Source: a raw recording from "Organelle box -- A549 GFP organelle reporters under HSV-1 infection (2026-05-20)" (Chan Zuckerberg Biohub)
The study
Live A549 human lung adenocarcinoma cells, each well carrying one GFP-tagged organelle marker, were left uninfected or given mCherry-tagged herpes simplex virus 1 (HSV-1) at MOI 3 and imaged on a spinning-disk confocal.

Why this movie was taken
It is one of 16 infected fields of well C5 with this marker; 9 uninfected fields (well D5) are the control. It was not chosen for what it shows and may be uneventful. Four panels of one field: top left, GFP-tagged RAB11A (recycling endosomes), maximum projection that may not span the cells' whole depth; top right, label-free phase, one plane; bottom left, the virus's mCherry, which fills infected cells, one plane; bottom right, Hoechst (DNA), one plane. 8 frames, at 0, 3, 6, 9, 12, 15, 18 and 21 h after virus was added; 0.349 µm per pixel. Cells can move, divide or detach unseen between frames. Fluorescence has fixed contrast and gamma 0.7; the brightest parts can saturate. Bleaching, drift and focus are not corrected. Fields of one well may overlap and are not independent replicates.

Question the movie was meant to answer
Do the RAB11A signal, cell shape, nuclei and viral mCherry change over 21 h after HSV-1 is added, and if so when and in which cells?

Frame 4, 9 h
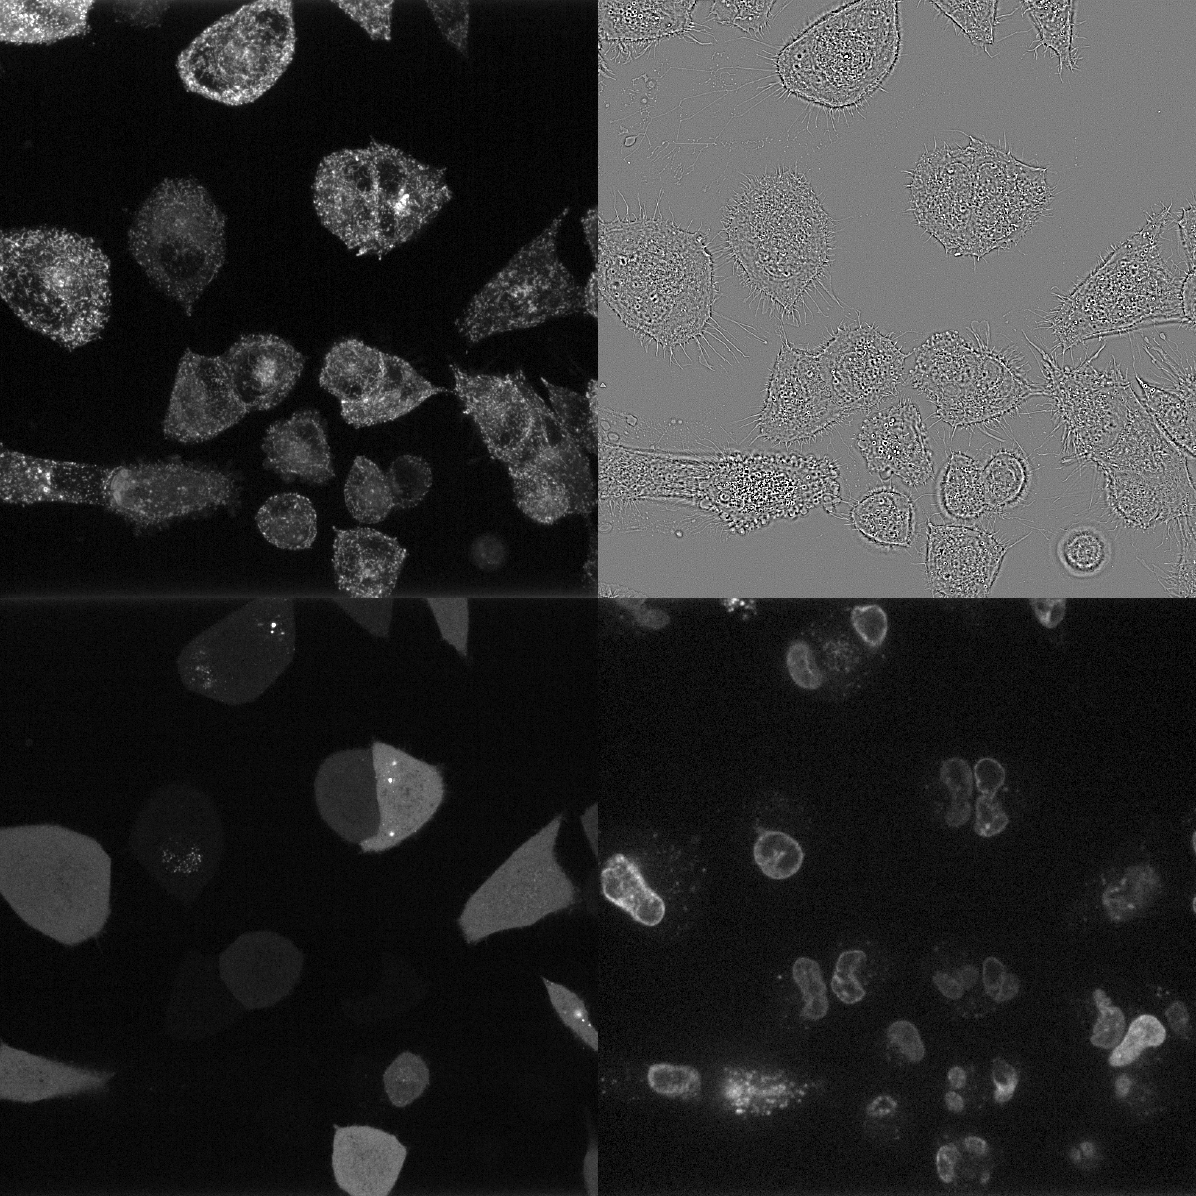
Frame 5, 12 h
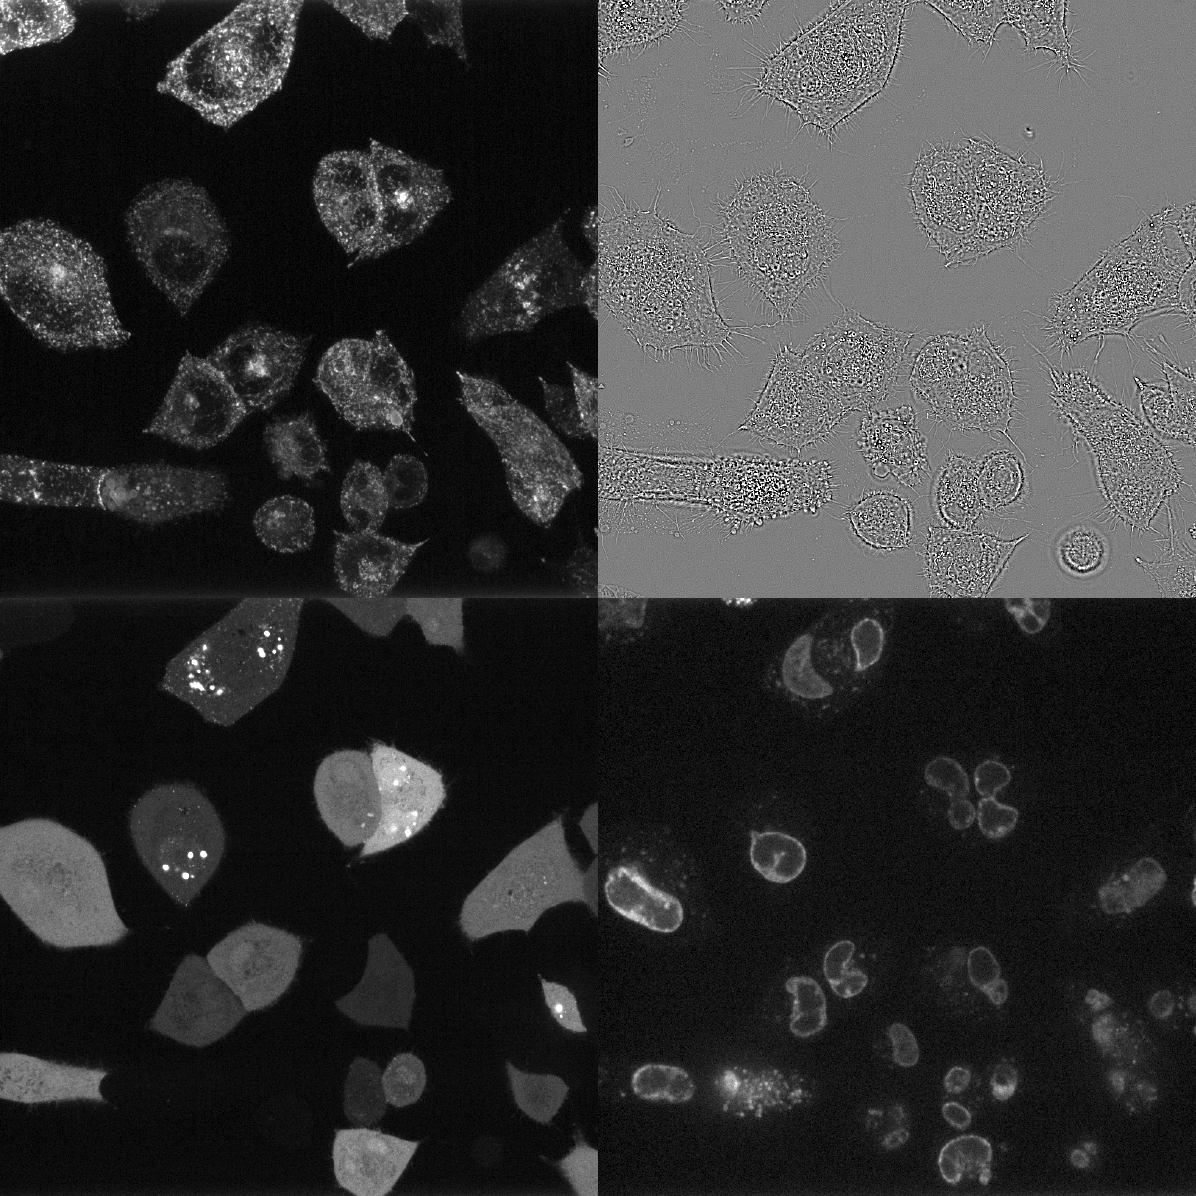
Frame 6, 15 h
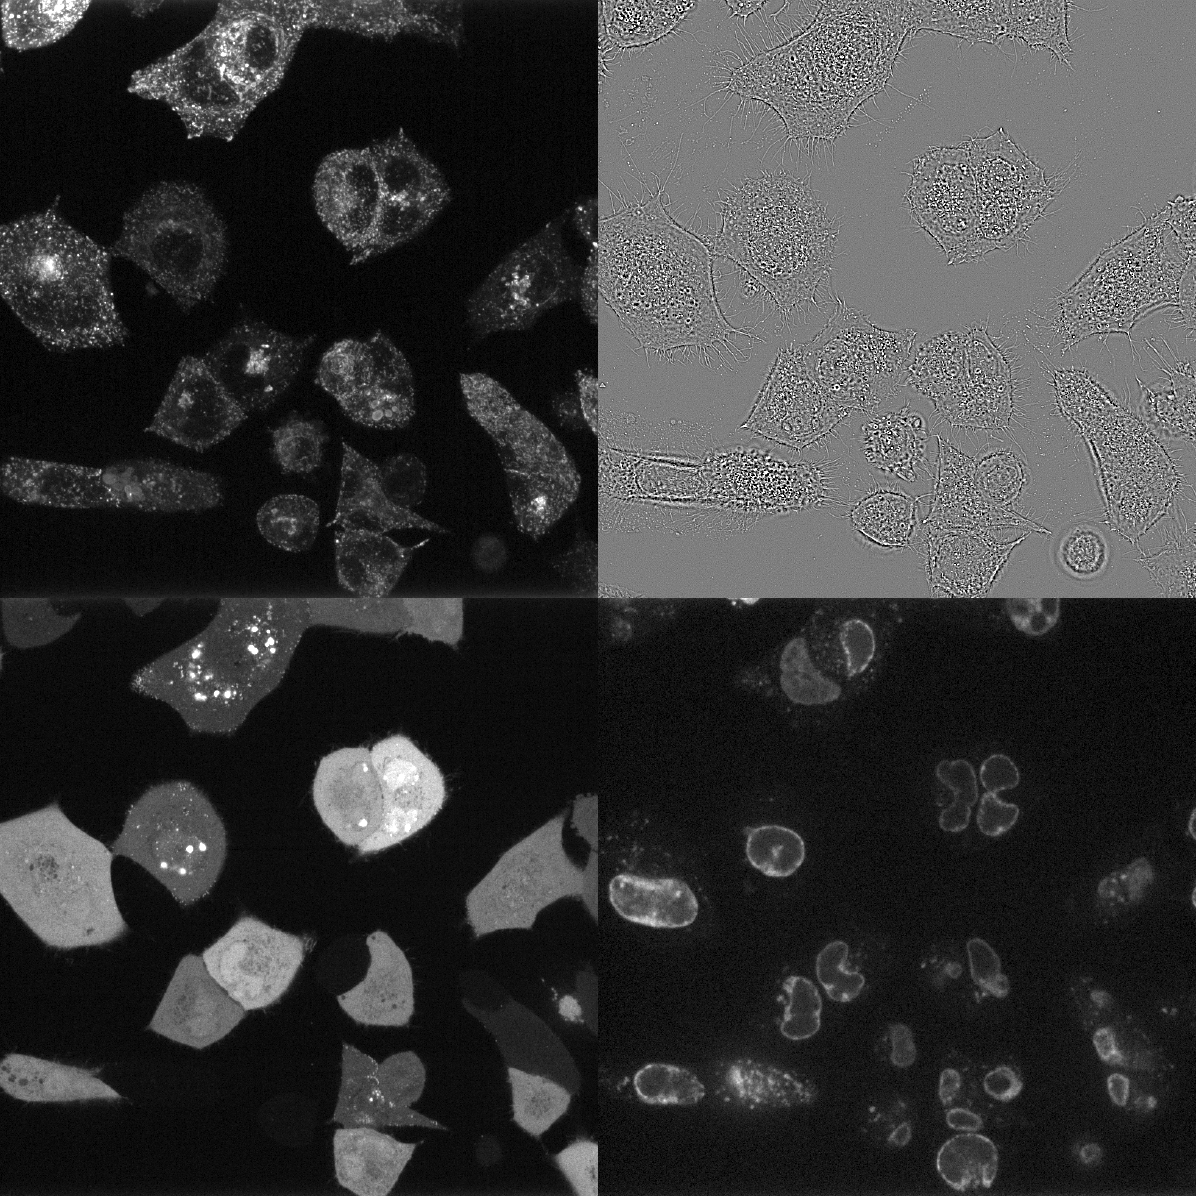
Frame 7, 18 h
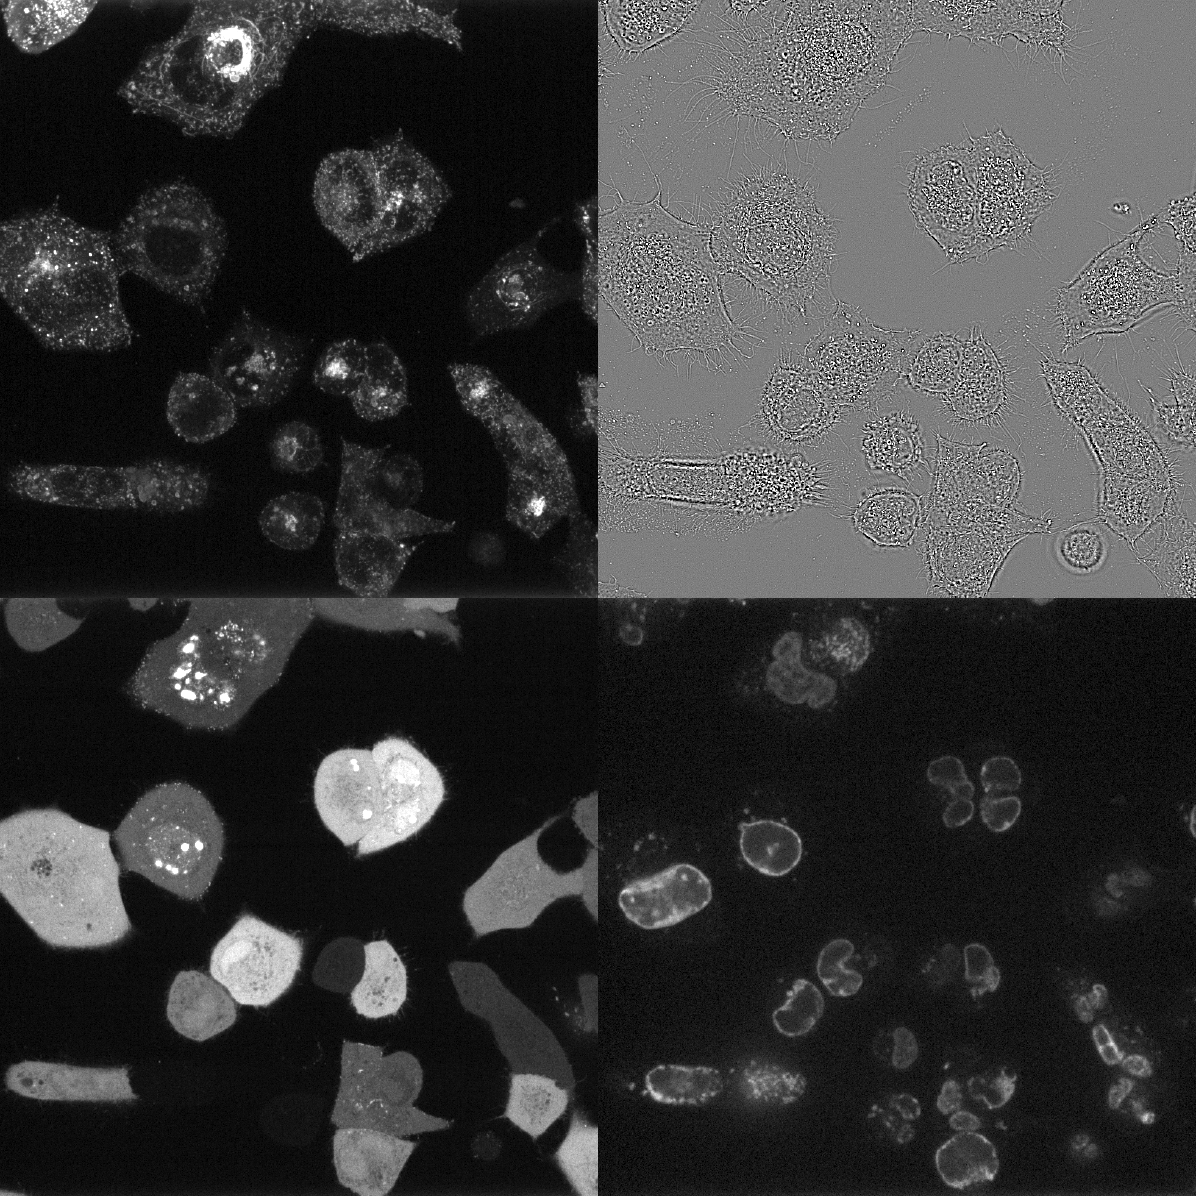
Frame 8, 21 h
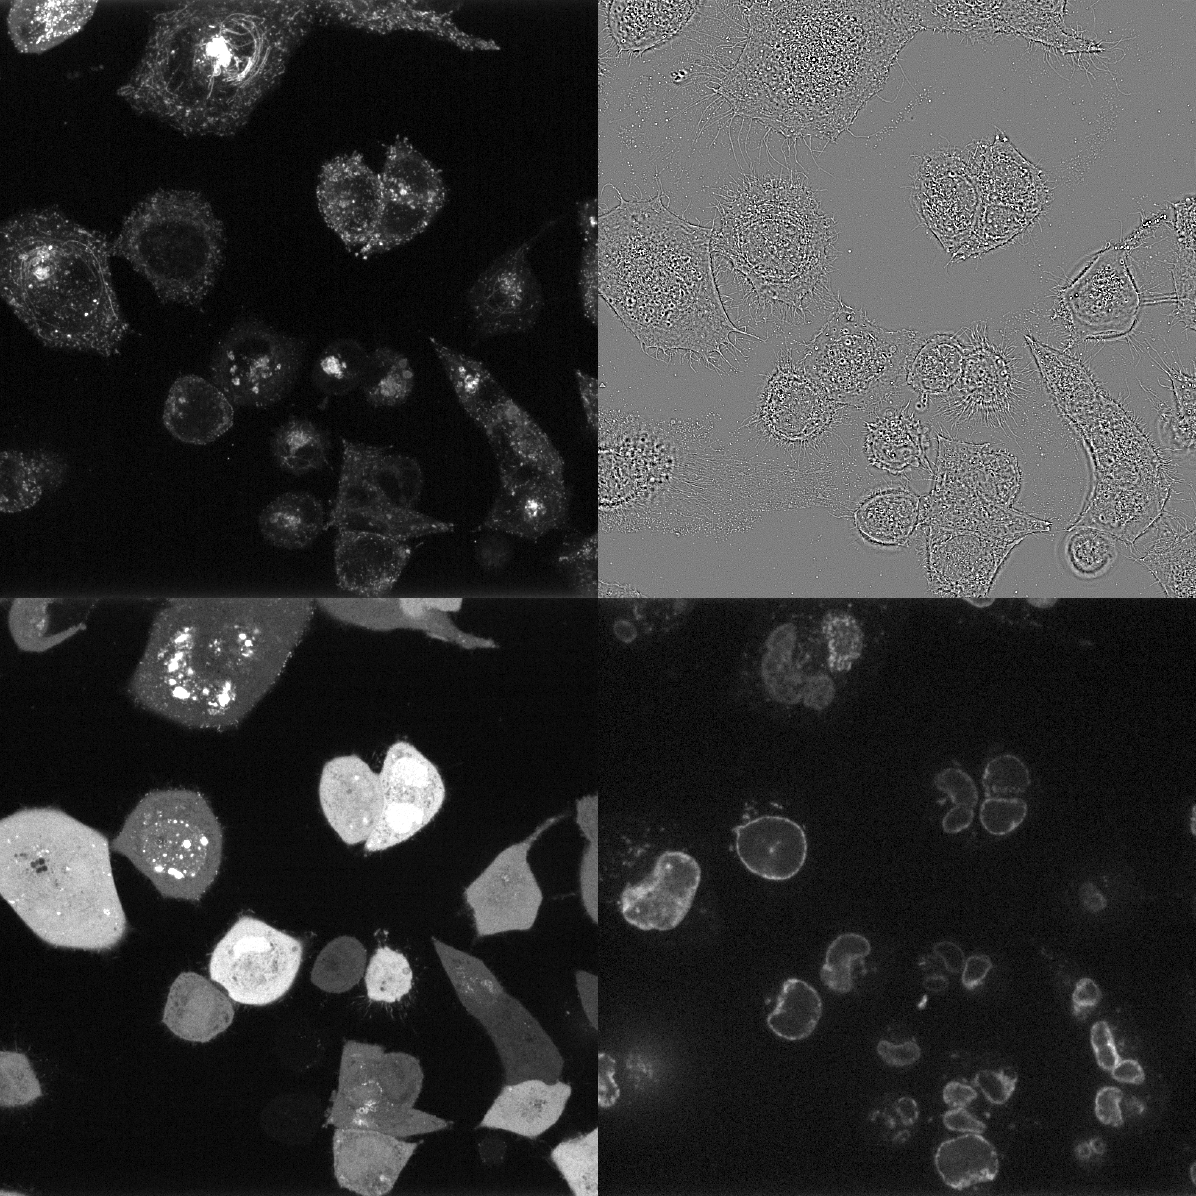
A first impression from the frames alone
Two nuclei sharing one cytoplasm go through different viral assembly patterns. At 9 h the right nucleus already carries a few bright mCherry spots, while the left shows mainly a field of fine specks. At 12-15 h both have large spots. At 18 h they diverge in the opposite sense: the left nucleus has larger spots, while the right turns to fine specks with a grainy Hoechst rim, and it regains larger spots at 21 h. The two nuclei share cytoplasm, so they should see the same viral proteins and host state. The difference therefore suggests local control, such as the number of viral genomes per nucleus, when they arrived, or capsid export. Both nuclei of the pair's right partner, by contrast, fill with mCherry at about the same time. Tilt in a single plane is the main alternative.

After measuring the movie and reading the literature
Sister nuclei probably differ by imaging plane
In one herpes-infected cell two nuclei looked different in their viral spots and host DNA, but other infected nuclei show the same smooth look whenever their edges are blurred in the slice, so the imaging plane is the likeliest cause.

The test this finding most needs, z-stacks of DNA and viral signal, cannot be run: both are single slices. The best substitute came out against the biological reading.

What is seen, in one cell: two nuclei carry mCherry spots from 9 h. The right nucleus leads slightly at 9 h, spot loads match at 15 h (32.9% and 31.9% of area), and they part at 18 h (427 saturated pixels on the left, 4 on the right) and 21 h (520 and 63). The reader missed a further difference: from 9 to 15 h the right nucleus has its DNA pressed to the rim (1.58, 2.12, 1.90) and the left does not (1.12, 1.17, 1.08), confirmed by a second measure. One outline and near-even cytoplasmic mCherry support a shared cytoplasm.

Could the single slice have produced this? Probably. At 18 h the right nucleus loses its rim, turns granular and gets a softer edge just as its large spots vanish, as a slice grazing its surface would look. For the left nucleus I asked how often infected nuclei lack a rim. Over four infected fields, sharp-edged ones lacked it in 2 of 29 (12 h) and 3 of 23 (15 h); soft-edged ones in 34 of 35 and 34 of 39. About a third of the soft, rimless ones were also smooth (24 of 68), which removes my earlier argument that a grazed nucleus must look granular. The left nucleus has an edge of 3.0-3.75 px at 9-15 h, at or beyond the uninfected 90th percentile, and its outline triples as the cell flattens. Uninfected nuclei can be sharp without a rim (29 of 34), so sharpness is not merely a rim detector, though the two measures are partly coupled.

The pattern of a smooth, spot-filled nucleus beside a rimmed sister was found in none of three other infected fields. Some sister nuclei there have unequal rims, at least one plainly from being out of plane.

What remains possible: the left edge at 12 h lies on the cut-off, its spots look sharp, and 5 of 52 sharp infected detections lacked a rim. I give true independence of the two nuclei 15%. The cause (genome number, timing, export) is untested, and so is 'assembly', since spots can be aggregates of a tagged protein (PMC3432071) and the tag is not named.

The rim itself is well-known HSV-1 chromatin margination (PMC6832731). No comparison of sister nuclei in one infected cell turned up in five searches, but this movie does not establish one.

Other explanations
1. Real difference in chromatin or replication-compartment growth between the nuclei, of any cause (genome number, arrival time, host state): about 15%. For: two measures, three frames. Against: edge test, n = 1, spot load equal at 15 h. No genome, ICP8 or capsid label, so the cause is untested.
2. Capsid export from R at 18 h: about 5%. For: specks over the RAB11A ring. Against: identity of the spots unknown, large spots return at 21 h.
3. Two mononucleate cells or swapped nuclei: about 5%. Against: one outline and near-even cytoplasmic mCherry; identity at 6 h not secured.
Separately, spots may be aggregates of a tagged protein (PMC3432071); the record does not name the tag, so 'assembly' is untested.

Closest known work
Nearest, opened at passages: PMC6832731, gradual HSV-1 chromatin margination with replication-compartment growth. Same: the rim. Different: no sister-nucleus comparison in the passages read. Also opened at passages: PMC8673650, marginated chromatin as a changing barrier; PMC5378911, late gaps in marginated chromatin, in 3D; PMC5161387, expression tracks founding genomes per cell, not per nucleus; PMC3432071, aggregates of tagged VP26; PMC7948757, staged infection with juxtanuclear endosomes. Searches aimed at multinucleate cells showed no comparison of sister nuclei in one herpes-infected cell. What would be left as new is only that comparison, and it is not established here.

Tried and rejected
My first draft argued that a grazed, marginated nucleus must look granular, so the smooth left nucleus was unmarginated. A check refuted this: 24 of 68 soft, rimless infected detections were smooth. Claim withdrawn and probability halved.
Automatic outlines in a check merged the nuclei; redone by hand. Whole-field focus loss at 18 h: two of three neighbour regions kept their sharpness, but 'left big' fell steadily from 0.20 to 0.13. Hoechst exclusion at left spots is modest (ratio 0.77-0.92); at right spots 1.38 at 12 h and 0.97 at 15 h, so no consistent exclusion. 'Both nuclei of the right partner fill together': seen by eye only; one region measured (0.29 to 0.8), so untested. Third panel of a check mis-cropped, unused.

